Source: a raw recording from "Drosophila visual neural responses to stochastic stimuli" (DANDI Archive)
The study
The authors alter ion channel expression in single cell types of the fly motion-detection circuit and image direction-selective T4 (light edges) and T5 (dark edges) cells, to ask how input timing relates to speed tuning. T4 receives excitation from Mi1 and Tm3 and inhibition from Mi4 and the amacrine cell CT1.

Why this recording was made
It is one of a collection comparing manipulated flies with driver-only controls. This living female has RNAi against the calcium channel cacophony in CT1. T4 and T5 express GCaMP6f (brighter when calcium rises); CT1 is not stated to be labelled. Left: fluorescence, fixed contrast. Right: dF/F against each pixel's 25th percentile in this clip, black -28.6% to white +411.8%, dim pixels damped. The session used visual stimuli, including random gratings, but what was shown in this clip and when is not stored. Clip 0-59.69 s, 195 frames, each averaging 4 raw frames (about 0.31 s; assumes 13 Hz, the file's series header says 3 Hz); first 780 of 12762 raw frames; 1 px smoothing. Apparently already motion-corrected (black margins and jumps possible); bleaching uncorrected. Stripes or uniform flicker are probably stray stimulus light. Scale and orientation unknown; no structures are labelled.

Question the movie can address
Does T4/T5 calcium fluorescence change during this minute, and if so where, when and for how long?

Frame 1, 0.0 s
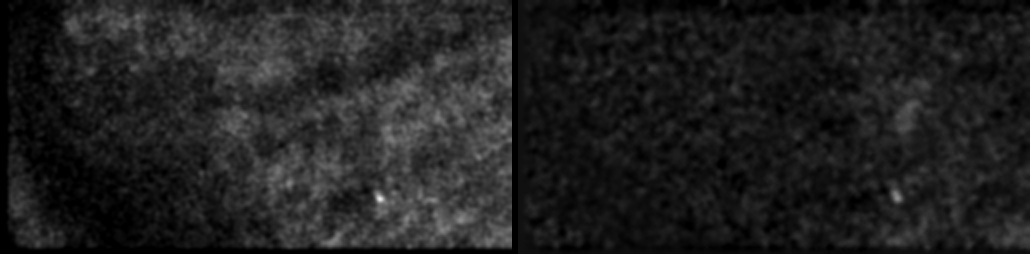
T4 and T5 are the fly's first direction-selective neurons. From other work, T4 dendrites in the medulla and T5 dendrites in the lobula compare excitation and inhibition arriving from neighbouring points of the eye, and their axons sort by preferred direction into four lobula plate layers. CT1, a GABAergic amacrine cell whose terminals act almost independently column by column, inhibits both types. Cacophony is the main presynaptic calcium channel, so its knockdown should weaken CT1's GABA release; if so, T4/T5 would lose part of the inhibition that shapes their speed tuning. This clip reports only T4/T5 calcium, and cannot reveal tuning without stimulus times or a control.

At the start, most T4/T5 processes sit near their own low-calcium baseline: GCaMP6f outlines diffuse neuropil, probably a mesh of fine neurites, split by a dimmer band, while dF/F is almost uniformly dark. One small patch within the brighter neuropil is mildly raised, perhaps a few neighbouring terminals or dendrites that are active or still decaying from earlier activity. A compact spot below it is bright in raw fluorescence and also somewhat above baseline, so it may be an active bouton or neurite. Which neuropil this is, and whether T4 or T5 dominates, cannot be told here.

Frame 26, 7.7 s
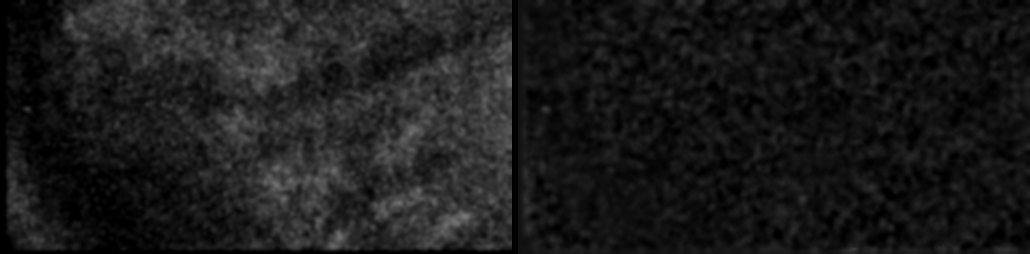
The T4/T5 population settles toward low calcium, and the only clear signals are local and end within about three seconds. The patch and compact spot seen at the start are both gone by 1.2 s. At that moment a thin, curved process next to the spot's former position stands out in both raw fluorescence and dF/F. It is fainter at 2.5 s and no longer distinct in dF/F by 3.7 s.

A brief calcium rise in one neurite, followed by calcium clearance and GCaMP6f's decay, would fit this time course. However, the neuropil texture also changes early, with oblique strands becoming clearer as the spot disappears, so a small shift in depth could have carried these structures through the imaging plane. That weakens my earlier reading of the spot as an active bouton.

From 3.7 to 7.7 s, no sustained or widespread response appears. Weakened CT1 inhibition, if present, is not producing obvious runaway T4/T5 activity here, though without stimulus times this quiet says nothing about tuning.

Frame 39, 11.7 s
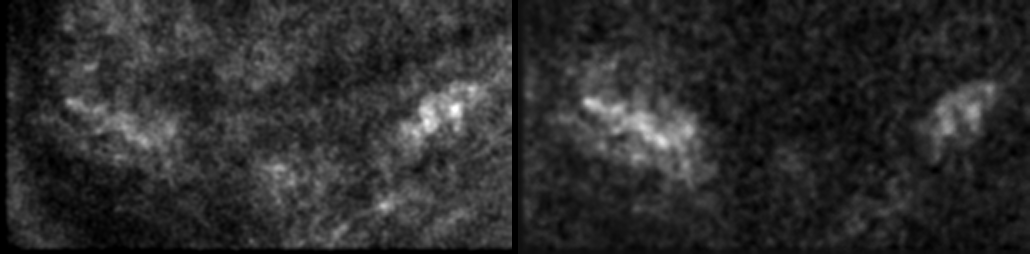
T4/T5 cells respond in three places, one after another, while most of the surrounding neuropil stays near baseline. The wedge of labelled tissue across the dark gap rises first, from about 8.3 s to some 55% above baseline at 9.2 s, and then decays. Processes on the oblique strand follow from about 9.8 s, reach roughly 125% at 10.8-11.1 s, and the activity then extends farther along the strand, as if neighbouring processes are being recruited. Near the dark tissue edge, a few faint puncta at 11.1 s become a compact group that saturates dF/F at 11.4 s; by 11.7 s it has become an elongated band reaching inward.

The inactive neuropil keeps its layout throughout, so calcium entry explains these signals better than a depth shift. Because T4/T5 arbors are retinotopic, a stimulus reaching different columns could produce this order; so could groups with different preferred directions. Other flies under the same protocol, driver-only controls included, also become active over about 8-12 s, so a stimulus rather than this fly's own behaviour is the likelier cause. CT1's contribution cannot be judged.

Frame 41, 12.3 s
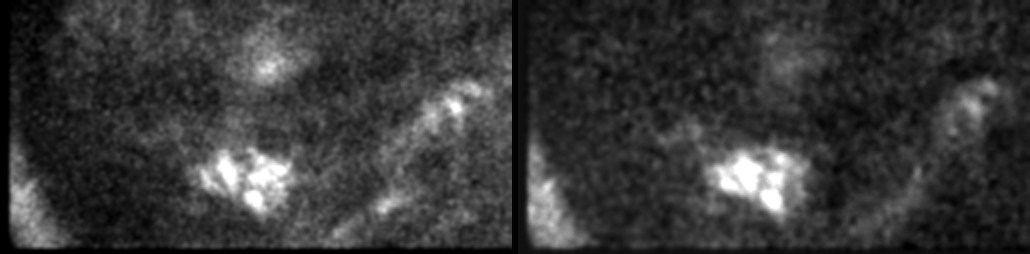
A front of T4/T5 activity now travels from the dark tissue edge inward, recruiting one set of processes after the next, as expected if a stimulus were crossing neighbouring retinotopic columns. The band seen at 11.7 s loses its outer end by 12.0 s while bright clumps appear farther along it. By 12.3 s the front has reached a compact cluster of rounded profiles, perhaps swollen terminals or neurite bundles, which is the strongest signal so far at about 340% above baseline.

Each site rises and falls within roughly half a second, losing half its signal in 0.25-0.45 s. A brief calcium pulse reported by a fast indicator could account for that, and the inactive neuropil largely keeps its texture, so tissue sliding through focus is not needed.

Two other places join in. The wedge across the dark gap climbs steeply to about 240%, with its inner border staying in place, so its own processes are probably responding. A diffuse patch also brightens on the far side of the dim band, level with the cluster, perhaps another arbor field of the same columns. The oblique strand stays in place and dims only modestly.

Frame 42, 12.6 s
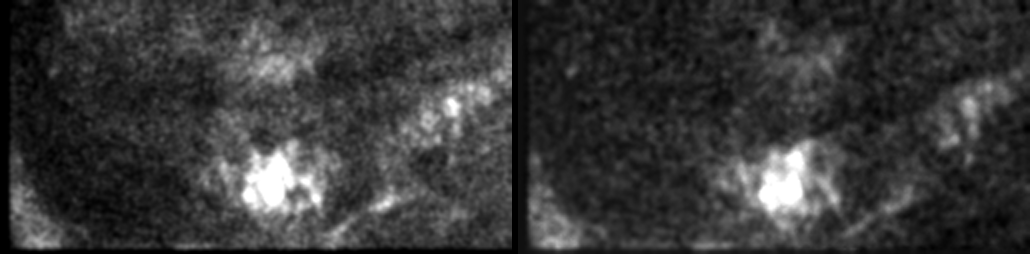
The T4/T5 front takes another step inward within about 0.3 s, and its crest now saturates dF/F. The outer profiles of the cluster, brightest at 12.3 s, are already falling, while those on the side nearer the oblique strand peak at about 375% above baseline. The cluster's changing outline is therefore what a moving set of active neurites would produce: the trailing processes quiet as the leading ones fill with calcium. Thin processes on both flanks are probably neurites of columns just before and just behind the crest.

The wedge across the dark gap falls from about 240% to 140% without its border moving, which fits calcium clearance. The diffuse patch beyond the dim band spreads in the same direction as the cluster, so two arbor fields appear to follow the same columns. The inactive neuropil shifts by no more than a pixel, although a very small local change in focus cannot be excluded.

The oblique strand keeps its brightest spot but becomes more punctate, and a thin neurite beside it sharpens, perhaps because it too has begun to respond.

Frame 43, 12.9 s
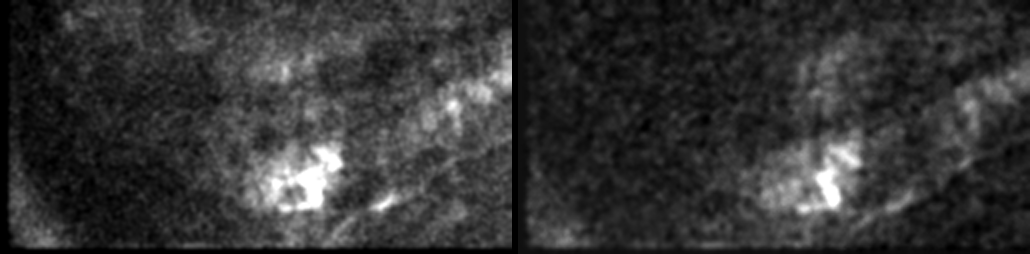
The T4/T5 front reaches the inner side of the cluster, keeping the pace and direction it has had since 11.4 s. The crest is now a narrow, angled profile nearer the oblique strand, at about 310% above baseline, with a short arm beyond it. The former core behind it has lost about half its signal in 0.3 s, the same quick fall seen at every site the front has passed, so calcium clearance is enough to explain it. In raw fluorescence, bright processes now surround a dim pocket, as the arbors of a few neighbouring columns might look when only some remain active.

The diffuse patch beyond the dim band moves the same way at the same time. Two separate fields advancing together fit one stimulus crossing one retinotopic map better than a wave spreading from cell to cell. The wedge continues to fade in place.

The oblique strand stays put, its brightest spot easing in dF/F, while the thin neurite beside it can be followed farther along. Texture near the strand changes slightly, so some refocusing may add to that neurite's visibility.

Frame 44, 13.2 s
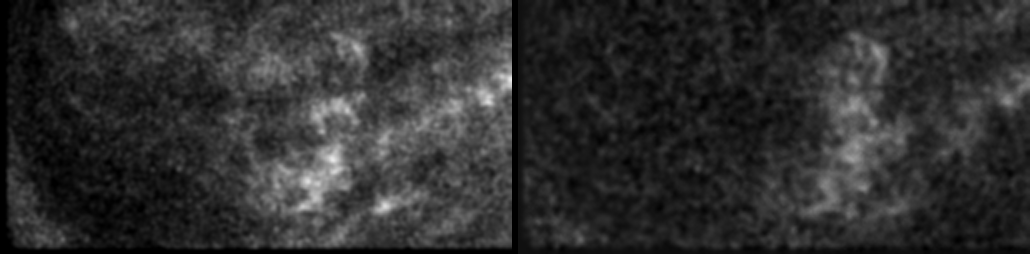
The T4/T5 front completes its run, about 1.8 s after it began at the dark edge, having crossed more than half of the field. The lower cluster loses its intense signal within about 0.3 s, and the narrow angled profile drops from the top of the dF/F range to a faint trace in nearly the same place, as calcium would leave neurites the front has passed.

Activity is now a modestly raised column of fine processes that runs from the cluster's inner side, across the dim band, to the diffuse patch on its far side, where an arched process appears. Its processes, at about 90-150% above baseline, peak later than any site nearer the dark edge, so they fit the last columns of the sequence seen through several depths of neuropil, with connecting neurites between arbor fields. That they are weaker than the cluster may mean that fewer of their cells prefer this stimulus, or that fewer lie in this focal plane.

The oblique strand's signal is now strongest farther along, continuing the same outward-to-inward order on its own stretch.

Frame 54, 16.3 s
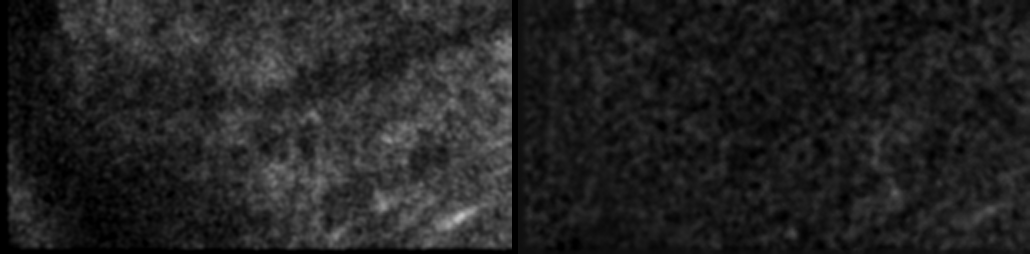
The T4/T5 population falls back to near baseline, and the column of fine processes vanishes by 13.8 s, within about 0.6 s. That is about as quick as the fall at sites the front passed earlier, so calcium clearance accounts for it; the dimmer band reappears because the processes over it have gone quiet. The first oblique strand also fades, barely raised at 13.8 s and indistinct at 14.2 s, so its elevated signal lasted roughly four seconds.

Two smaller signals follow. A straight bundle of parallel neurites, probably axons, rises from 14.2 s, peaks at 14.5-14.8 s at about double its baseline, and takes just over a second to lose half of that. It stays visible at rest in raw fluorescence, so a calcium rise in processes already in focus is the simplest reading. At 15.7 s a punctum brightens beside a faint curved process and has largely faded by 16.3 s. It lies within a pixel of the compact spot seen at the very start, so one bouton or neurite in that place probably became active again, although its brevity leaves a small focus change possible.

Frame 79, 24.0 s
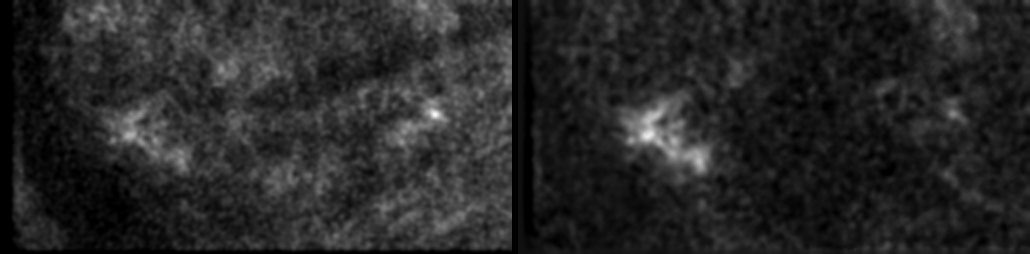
T4/T5 processes stay quiet for about six seconds, then repeat much of their earlier sequence, at the same places and in the same order. The lull is broken only by a punctum and thin oblique process, faintly raised around 18.8-20.6 s, probably a bouton and its neurite. At 22.5 s rounded profiles on the oblique strand rise to about 80% above baseline, together with a patch at the edge of the field. Activity then jumps to the dark tissue edge: a group there brightens at 23.4 s, a compact one farther in by 23.7 s, and by 24.0 s a branched cluster with two bright lobes, at about 200%, leads.

This resembles the 9.8-11.7 s episode, with the strand first, the dark edge about a second later and then a step inward. A repeated stimulus reaching the same retinotopic columns best explains it, and flies in other recordings under the same protocol, controls included, also rise over about 23-26 s. The inactive neuropil keeps its texture, so tissue displacement is not needed to explain the signal. Onset alone does not implicate CT1.

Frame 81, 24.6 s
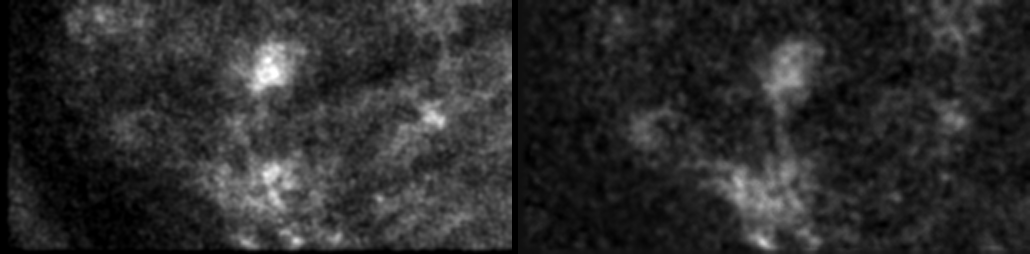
The active T4/T5 processes change in sequence, each group beside the last and always inward from the dark tissue edge, as expected if a local stimulus crosses neighbouring retinotopic columns. By 24.3 s the first lobe of the cluster has mostly faded, while the lobe at its far end stays raised and becomes the start of a continuous oblique band. By 24.6 s the signal has spread past that into a broad, textured patch where the bright cluster lay in the earlier sweep. A compact mass on the far side of the dim band has risen within 0.3 s to about 120% above baseline, joined to the patch by a thin process. That may be one columnar group seen as two arbor fields with connecting neurites, such as dendrites and terminals, but I cannot identify either.

The spot on the oblique strand and the background neuropil keep their layout, so wholesale tissue movement explains this poorly. Direction, path and pace match 11.4-12.3 s, which favours the same stimulus motion repeated. CT1's contribution cannot be established.

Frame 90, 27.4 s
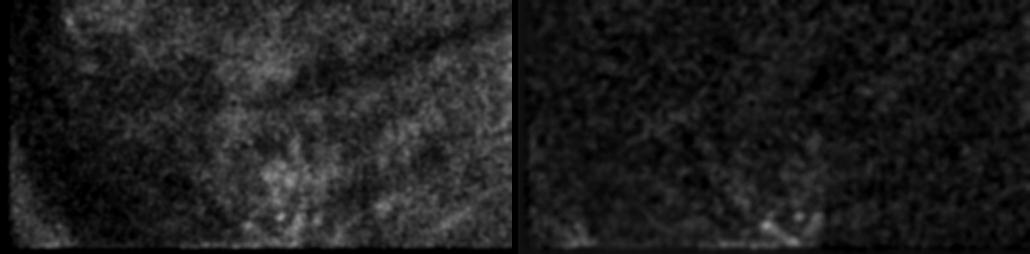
T4/T5 activity peaks at 24.9 s, makes its last step inward at 25.2 s and then dies away, returning the population to near baseline. At 24.9 s a bright mass and a process running from it to the border lead, saturating dF/F. By 25.2 s they, the compact mass beyond the dim band and much of the broad patch have faded, and a sharply defined, twisting process toward the oblique strand is strongest, with a thinner branch running away from it. The whole inward sweep took about 1.8 s, like the one at 11.4-13.2 s.

The twisting process dims steadily through 25.5 and 25.8 s and is barely raised by 26.5 s. That fits calcium clearance and GCaMP6f decay, and a branched tuft remaining in raw fluorescence shows that some neurites there stay in focus. A small separate profile near the start of the path stays raised until 25.8 s, long after the sweep passed it, so a few processes respond more slowly.

At 27.4 s only puncta by the registration border remain raised, too near the edge to trust. No prolonged activity appears that weakened CT1 inhibition might explain.

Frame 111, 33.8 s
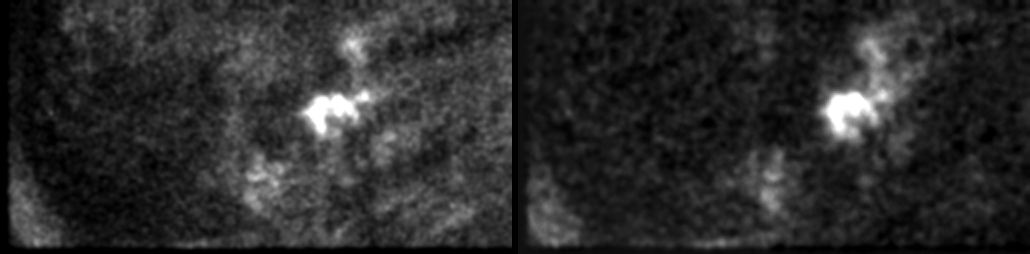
T4/T5 processes stay near baseline for about five seconds, then a third response starts, in a different order from the first two. During the lull, the puncta by the registration border hold roughly the same place and fade, until they are indistinct by 31.7 s, which makes slowly quieting boutons plausible, though the edge limits confidence.

The wedge across the dark gap and a group in the lower neuropil rise first, to about 87% and 70% above baseline at 33.2 s. At 33.5 s a diffuse patch appears near the edge of the field beyond the dim band. By 33.8 s a lobed mass at the dim band saturates dF/F and is just as prominent in raw fluorescence, with a thin process linking it to a weaker patch beyond. Strong calcium entry into a few neighbouring arbors or terminals would produce this; the wedge's border does not move and the surrounding neuropil keeps its texture, so displacement is not needed.

Strong activity has now begun at about 11.4, 23.4 and 33.5 s. Other flies under the same protocol, controls included, also respond at 33-35 s, so repeated stimuli are much likelier than fly movement.

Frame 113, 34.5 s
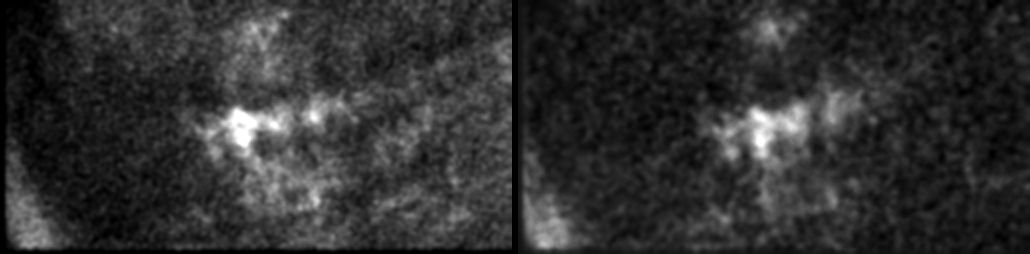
T4/T5 activity now runs the opposite way from the two earlier sweeps, toward the dark tissue edge, and in a different layer. The lobed mass holds its place at 34.2 s while two smaller groups brighten beside it on the outer side; by 34.5 s they lead and the mass is falling. This row lies along the dim band and now reaches roughly 200-370% above baseline at its brightest sites. The neighbouring lower layer, which led when activity ran inward, is only about a third as strong as in the first sweep.

One layer favouring one direction and its neighbour the opposite is what T4/T5 terminals in the lobula plate would show: elsewhere, layer 1 prefers front-to-back motion and layer 2 back-to-front [PMC5582866]. I am guessing that the row and the lower layer are such a pair, since no structure is labelled here. A stimulus that reversed direction would then explain both the new path and the new layer.

Weaker spots in the lower layer do not follow the row's order and may belong to cells of another preferred direction. The wedge brightens with its border in place, so it is probably responding too. CT1's contribution remains untested.

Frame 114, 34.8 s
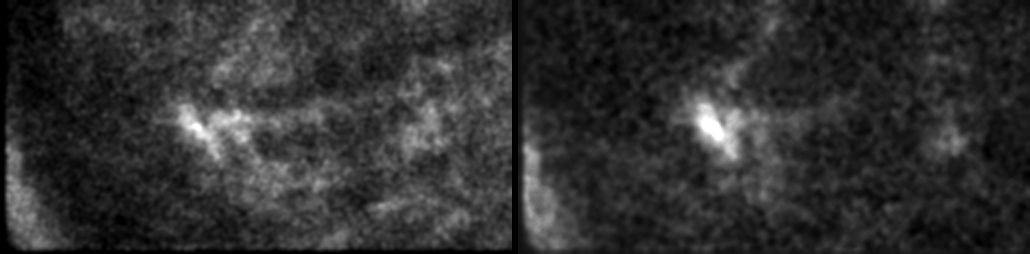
The wave of T4/T5 activity takes another step toward the dark tissue edge, as expected if a stimulus were still moving across retinotopic columns. Processes there, already weakly raised at 34.5 s, give way to a slanted, elongated profile that saturates dF/F, perhaps a terminal or thick neurite. The former leaders stay only modestly raised, and the inner part of the row is barely above baseline.

A faint trace of the row keeps its place, and the new profile has its own outline, so a sideways slide of one bright structure explains this poorly. Each site on the row loses half its signal within about 0.3-0.5 s, about as fast as in the earlier sweeps, so calcium clearance is sufficient. The wedge stays near its maximum, about 150% above baseline, with the same inner border.

The patch beyond the row fades to a thin strand, while a modest new patch rises far behind the front, on the oblique strand. It does not belong to the travelling row and may be cells with a different preferred direction or a later part of the stimulus.

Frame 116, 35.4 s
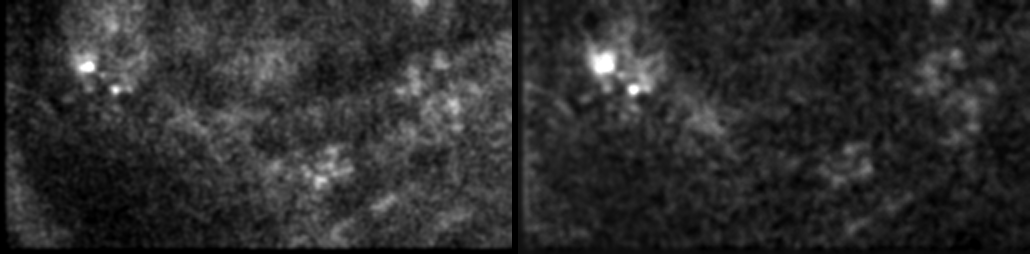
The T4/T5 wave takes two more steps toward the dark tissue edge, completing a run of about 1.9 s, close to the duration of each earlier sweep. By 35.1 s the slanted profile has softened but holds its place, while a diffuse patch, perhaps the next columnar arbor, rises beyond it. By 35.4 s the profile is a faint trace, and two compact puncta beside the patch saturate dF/F. Stepwise fading in place fits calcium clearance and GCaMP6f decay, strengthening the case for sequential recruitment.

The puncta are probably boutons or neurites cut end-on. The larger one was faintly visible at 35.1 s, so calcium probably rose in a structure already present, at the point where the front had just arrived. The neuropil around them keeps its texture, so a depth shift is not needed, though fine filaments near the wedge leave a small one possible.

Puncta also brighten on the oblique strand and in a lower group, behind the front, while the wedge fades nearly to baseline in place. These later groups are out of step with the front and may belong to cells with other preferred directions.

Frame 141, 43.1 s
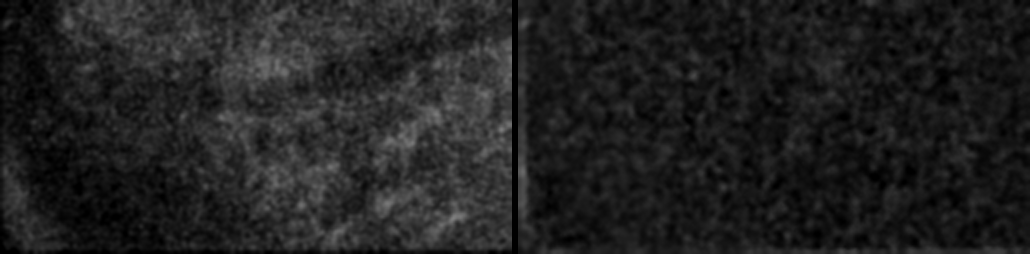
The T4/T5 population returns to low calcium after the third sweep, but a weaker, later response follows before it settles. The saturated puncta fall by about half within 0.4 s and are at baseline by 36.3 s, with the diffuse resting neuropil and its dimmer band back in view, as calcium clearance and GCaMP6f decay would give.

The clumped puncta around the oblique strand, probably boutons or small neurites, ease at 36.3 s but then climb again to about 55% above baseline at 37.5 s. Processes at the edge of the field next to them peak at 37.5-38.2 s, and a compact group in the lower neuropil lights up briefly at 38.2 s. This is a second, modest recruitment of other cells rather than a lingering tail of the sweep, and it is essentially over by 39.4 s.

The cells then stay quiet to 43.1 s, apart from one brief punctum at 40.3 s at the site of the earlier 15.7 s punctum, so any weakened CT1 inhibition is not sustaining activity here.

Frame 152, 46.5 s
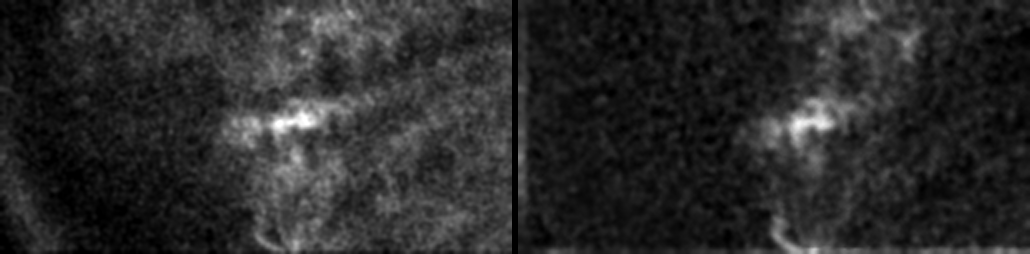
T4/T5 cells stay near baseline until 45.2 s, then respond strongly for a fourth time, again from the field's inner edge toward the dark tissue edge. A patch at the edge of the field appears at 45.5 s, and at 45.8 s a lobed cluster there is brightest, at about 220% above baseline. Fine threads below it, probably neurites, spread at 46.2 s. By 46.5 s the lead has passed to a compact, branched mass near the inner end of the dim band, while the first cluster leaves a weak, forked trace in place, as expected if calcium were clearing there while another retinotopic group was recruited.

The active row is the one that led the third sweep, and the lower layer that led the first two is again weak, so the same direction-preferring processes are probably being driven. The start comes 12 s after the third, and other flies under the same protocol mostly respond around then too, which makes a repeated stimulus the likely cause.

A diffuse column of fine processes now spans the field through the mass, perhaps connected arbors. The resting strands look slightly blurred, so a little refocusing may contribute. The recurrence says nothing specific about CT1.

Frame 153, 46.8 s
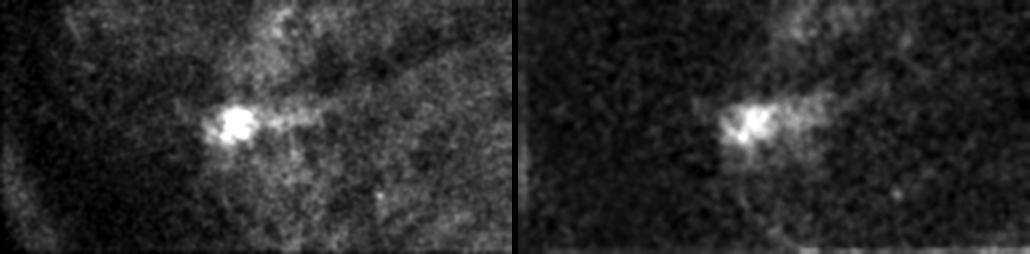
The fourth T4/T5 response moves one group farther along the row, toward the neuropil that is dark at rest, as expected if a stimulus were crossing neighbouring retinotopic columns. The new leader, a compact cluster now saturating dF/F, sits where a weaker patch was already raised at 46.5 s, so calcium probably climbed in arbors or terminals that had begun responding. The former leader loses its branched outline and leaves a diffuse, modest rise in place.

The same site reached only about 50% above baseline when activity ran the other way at 12-13 s and 24-26 s, against more than 300% now. A structure so responsive to one direction of travel and so weak to the other behaves as direction-selective terminals should, and so far it gives no sign that this selectivity is lost, although how much CT1's inhibition matters to it cannot be judged.

Activity on the far side of the dim band shifts the same way. A parallel shift could mean the tissue slid, but the tissue margin stays nearly still and the old site keeps a trace. Fine processes below the cluster fade within 0.3 s, through falling calcium or slight refocusing.

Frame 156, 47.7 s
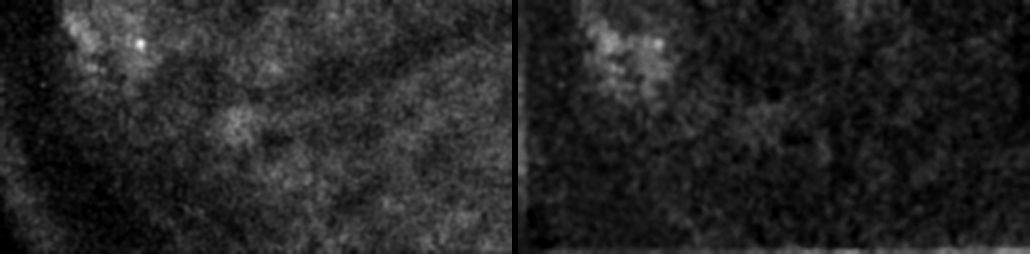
The fourth T4/T5 response travels two more steps the same way into neuropil that is dark at rest, its trail quieting behind it, as expected if a stimulus kept crossing retinotopic columns. At 47.1 s the saturated cluster softens in place while a slanted process rises beside it. By 47.4 s activity is weak and spread across old and new sites, and by 47.7 s it has gathered into a two-lobed group with one bright punctum, probably neighbouring arbors or terminals, near the tissue's dark edge.

The former leader dims stepwise over about 0.9 s and remains a faint spot in raw fluorescence at the same place, which fits calcium clearance and GCaMP6f decay better than sliding tissue. Two thin, straight neurites visible only at 47.4 s suggest that some refocusing continues.

The newest group is weaker than the 46.8 s cluster, perhaps because fewer processes are active or in focus. CT1's contribution remains untested.

